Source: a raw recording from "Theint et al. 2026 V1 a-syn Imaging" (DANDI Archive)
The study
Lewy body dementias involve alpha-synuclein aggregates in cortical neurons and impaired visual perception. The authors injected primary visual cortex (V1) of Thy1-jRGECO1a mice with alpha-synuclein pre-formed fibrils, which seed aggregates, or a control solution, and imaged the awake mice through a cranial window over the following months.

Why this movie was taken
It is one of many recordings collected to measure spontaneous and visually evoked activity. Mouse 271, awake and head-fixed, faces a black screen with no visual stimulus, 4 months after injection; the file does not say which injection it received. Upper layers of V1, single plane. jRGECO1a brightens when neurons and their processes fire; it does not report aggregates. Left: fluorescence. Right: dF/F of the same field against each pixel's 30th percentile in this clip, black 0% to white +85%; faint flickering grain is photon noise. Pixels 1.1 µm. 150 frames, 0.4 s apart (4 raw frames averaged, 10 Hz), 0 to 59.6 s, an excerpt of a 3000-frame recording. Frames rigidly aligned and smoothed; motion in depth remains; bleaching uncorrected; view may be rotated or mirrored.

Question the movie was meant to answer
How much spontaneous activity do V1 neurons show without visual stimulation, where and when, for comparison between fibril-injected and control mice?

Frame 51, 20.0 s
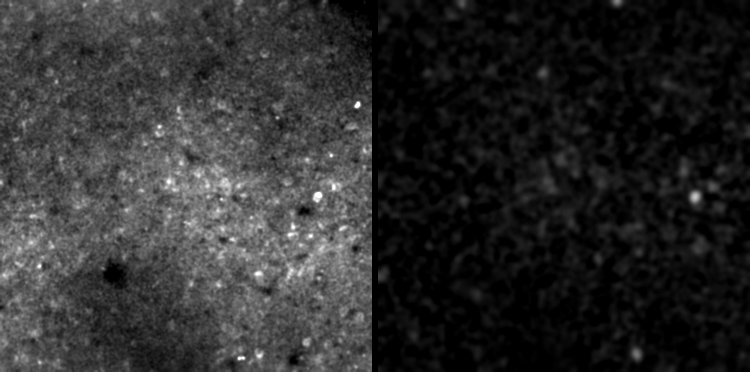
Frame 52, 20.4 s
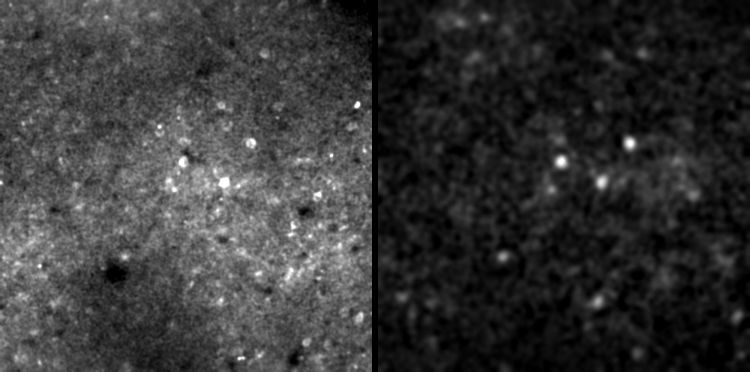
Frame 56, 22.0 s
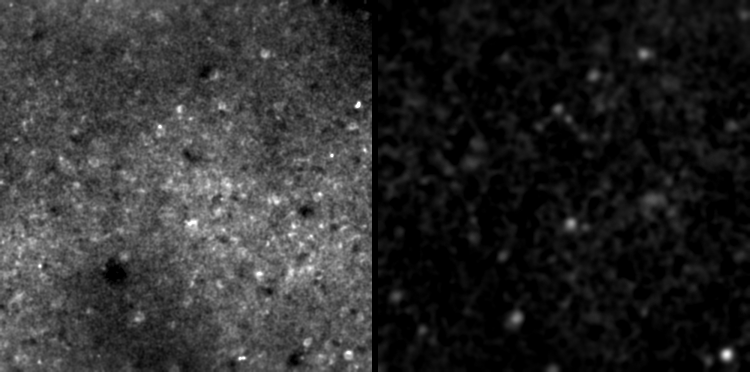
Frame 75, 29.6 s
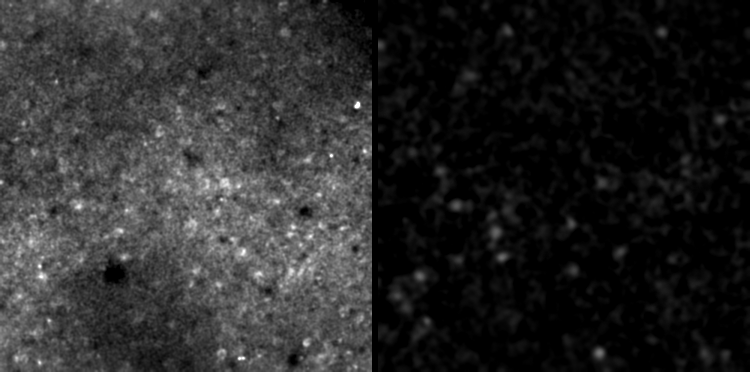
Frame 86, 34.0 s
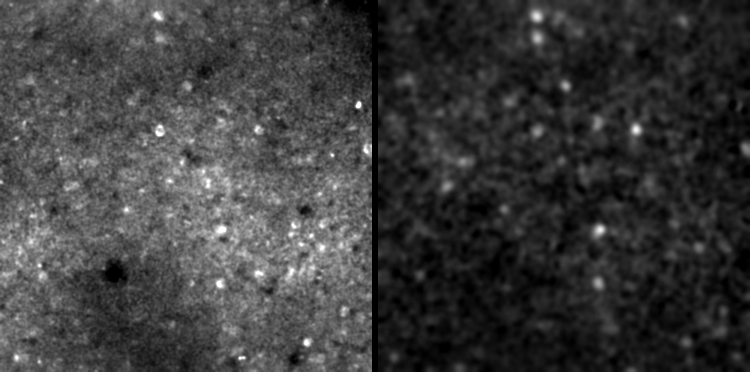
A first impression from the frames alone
A corner cluster fires mainly while the rest of the field is quiet. Seen: somata in this corner are among the few or the strongest signals at 15.2, 16.8, 25.2, 28.8 and 35.6 s, when neuropil and most other cells are near or below baseline. At 16.8 s two touching cells fire together in an almost black field. The notes describe these events one by one; the repeated preference for low population activity is not explained. Inference: this could be a local subnetwork released when shared drive or inhibition falls, or a locally hyperexcitable spot. The second would matter for seeded synuclein, but treatment and aggregates are unknown. Against it: corner cells also appear at 50.8 and 58.0 s, in less quiet periods, and the sampled frames are few.

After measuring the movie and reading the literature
A busy corner, not a quiet-time cluster
A patch of nerve cells in one corner of mouse visual cortex is real and fairly active, but only 7 of its 38 strong events in one minute fell in quiet frames, about what chance would give, so a preference for quiet moments is not supported, although four of its cells picked afterwards lean weakly that way.

Cortical neurons differ in how closely they follow their neighbours. The first reader proposed that somata in the lower-right corner of this V1 field fire mainly when the rest is silent, suggesting release from shared inhibition or a hyperexcitable spot.

What could not be tested comes first: the other 2400 frames, the same cells in another session, treatment, aggregates and behaviour. The same mouse's two other movies show different fields, and the source paper was not readable.

The cells are there. Ring-shaped somata beside a dark gap brighten in the named frames, and at 16.8 s two touching cells light up while neuropil and distant cells are near their minimum. Residual displacement is about half a pixel at most and unrelated to the events.

The rule is not supported. Only 2 of 5 named times are quiet by both neuropil and distant-cell activity. Of 38 strong events in the eight tight-corner cells, 7 (18%) peak in doubly quiet frames, which are 21% of the minute. Activity in low, middle and high neuropil thirds is flat (7.8, 7.3, 7.5%), whereas cells elsewhere rise from 3.2 to 5.7%. Summed corner activity correlates weakly and positively with distant cells (+0.13), ordinary for equal-sized groups. It is -0.06 in frames 39-90 and +0.39 in the rest.

Some measurements lean the other way. The four cells behind most named events are active in 12.5% of low against 6.5% of high neuropil cell-frames, above all comparison windows. But they were chosen because of those events, time-shifting gives p = 0.11 (0.38 without detrending), and without the named times the lean reverses (rank 0.62). The eight cells' neuropil alignment is also low, at about the 5th-10th percentile of windows. My idea that the choice of stills caused the impression failed: displayed frames show a positive correlation (+0.20). A planted moderate bias in all eight cells would have been seen; a weak one might not.

The corner is not one ensemble: pair correlations lie between -0.35 and +0.16. Its distinctive feature is a high event rate, at the 97.5th percentile of windows; whether that means hyperexcitability is untested. Inference: a busy patch with ordinary, mixed coupling produced a few coincidences in one short excerpt, most visible against black.

Active cells with negative population correlation occur in all six movies, from four mice (19-43% of active cells), in line with the soloist-chorister continuum in mouse V1 (PMC6557841). Nothing established here is new.

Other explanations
1. Small subnetwork released when shared drive falls (about 7%). For: four-cell subset, 12.5% active in low against 6.5% in high neuropil thirds; 15.2 and 16.8 s. Against: subset chosen on its events, shift p 0.11-0.38, rank 0.62 without the named times, no synchrony, other frames than 39-90 give tight-8 r +0.39.
2. Locally hyperexcitable spot, by synuclein or otherwise (about 5%). For: event rate at the 97.5th window percentile. Against: corner chosen for being bright; treatment and aggregates unknown; cells not co-active; no repeat session of this field.
3. Network-uncoupled interneurons (about 1%). Thy1 lines label mainly pyramidal cells (established knowledge); cell type untested here.
4. Motion, focus or alignment artefact (about 2%). Sub-pixel shifts, shift r -0.09, sharpness r +0.21; motion in depth cannot be fully excluded.
5. Processing effect on the quiet measure. Detrending matters a little: tight-8 rank is 0.50 against detrended and 0.53 against undetrended neuropil; surround size does not change the sign.

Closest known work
Nearest opened: PMC6557841 (passages): spontaneous two-photon imaging in mouse V1 L2/3; pyramidal cells span a continuum from weakly coupled soloists to strongly coupled choristers, and an SST subtype is uncoupled. Same: active cells with weak population coupling beside coupled ones. Differs: no injection, other indicator, no spatial cluster. Nothing established is left as new; only an untested compact quiet-leaning group of four cells.
PMC8643497 (passages): striatal fibril seeding, awake S1 imaging; raised spontaneous activity and whisking-related correlation; its reference 27 (not opened) is on clusters of hyperactive neurons near amyloid plaques. Differs: area, injection route, and treatment is known there.
PMC13171287 (abstract opening only): soloists, choristers and ON/OFF states in macaque V1/V4.
PMC7224697 (abstract opening only): population coupling and plasticity.
PMC11291145 (abstract opening only): motor cortical hyperexcitability associated with synuclein aggregation.

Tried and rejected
Tests needed and run: quietness of named times; event counts by thirds; circular shifts; equal-sized windows; two quiet measures, detrended or not; three surrounds and none; corner definitions of 4, 5, 8 and 15 cells; removal of the named times; frames 39-90 against the rest; displayed against undisplayed stills; shift and sharpness; planted clusters. Needed and not possible: the other 2400 raw frames, the same field in another session, treatment, aggregates, running or pupil, cell type.
Could processing produce it? Excerpting could: 60 of 300 s holds few independent quiet periods, and one of them (15-17 s) carries much of the impression. Averaging 4 raw frames (0.4 s) can merge close events, but not make a corner prefer quiet. The per-pixel 30th-percentile display blackens quiet frames and makes any event stand out. Maximum projection was used only to find cells and favours bright ones. The right panel is not surround-corrected, so its +0.17 to +0.24 correlation with the field partly reflects neuropil. Some of the 242 spots may be dendrites or duplicates; 0.05% of pixels clip.

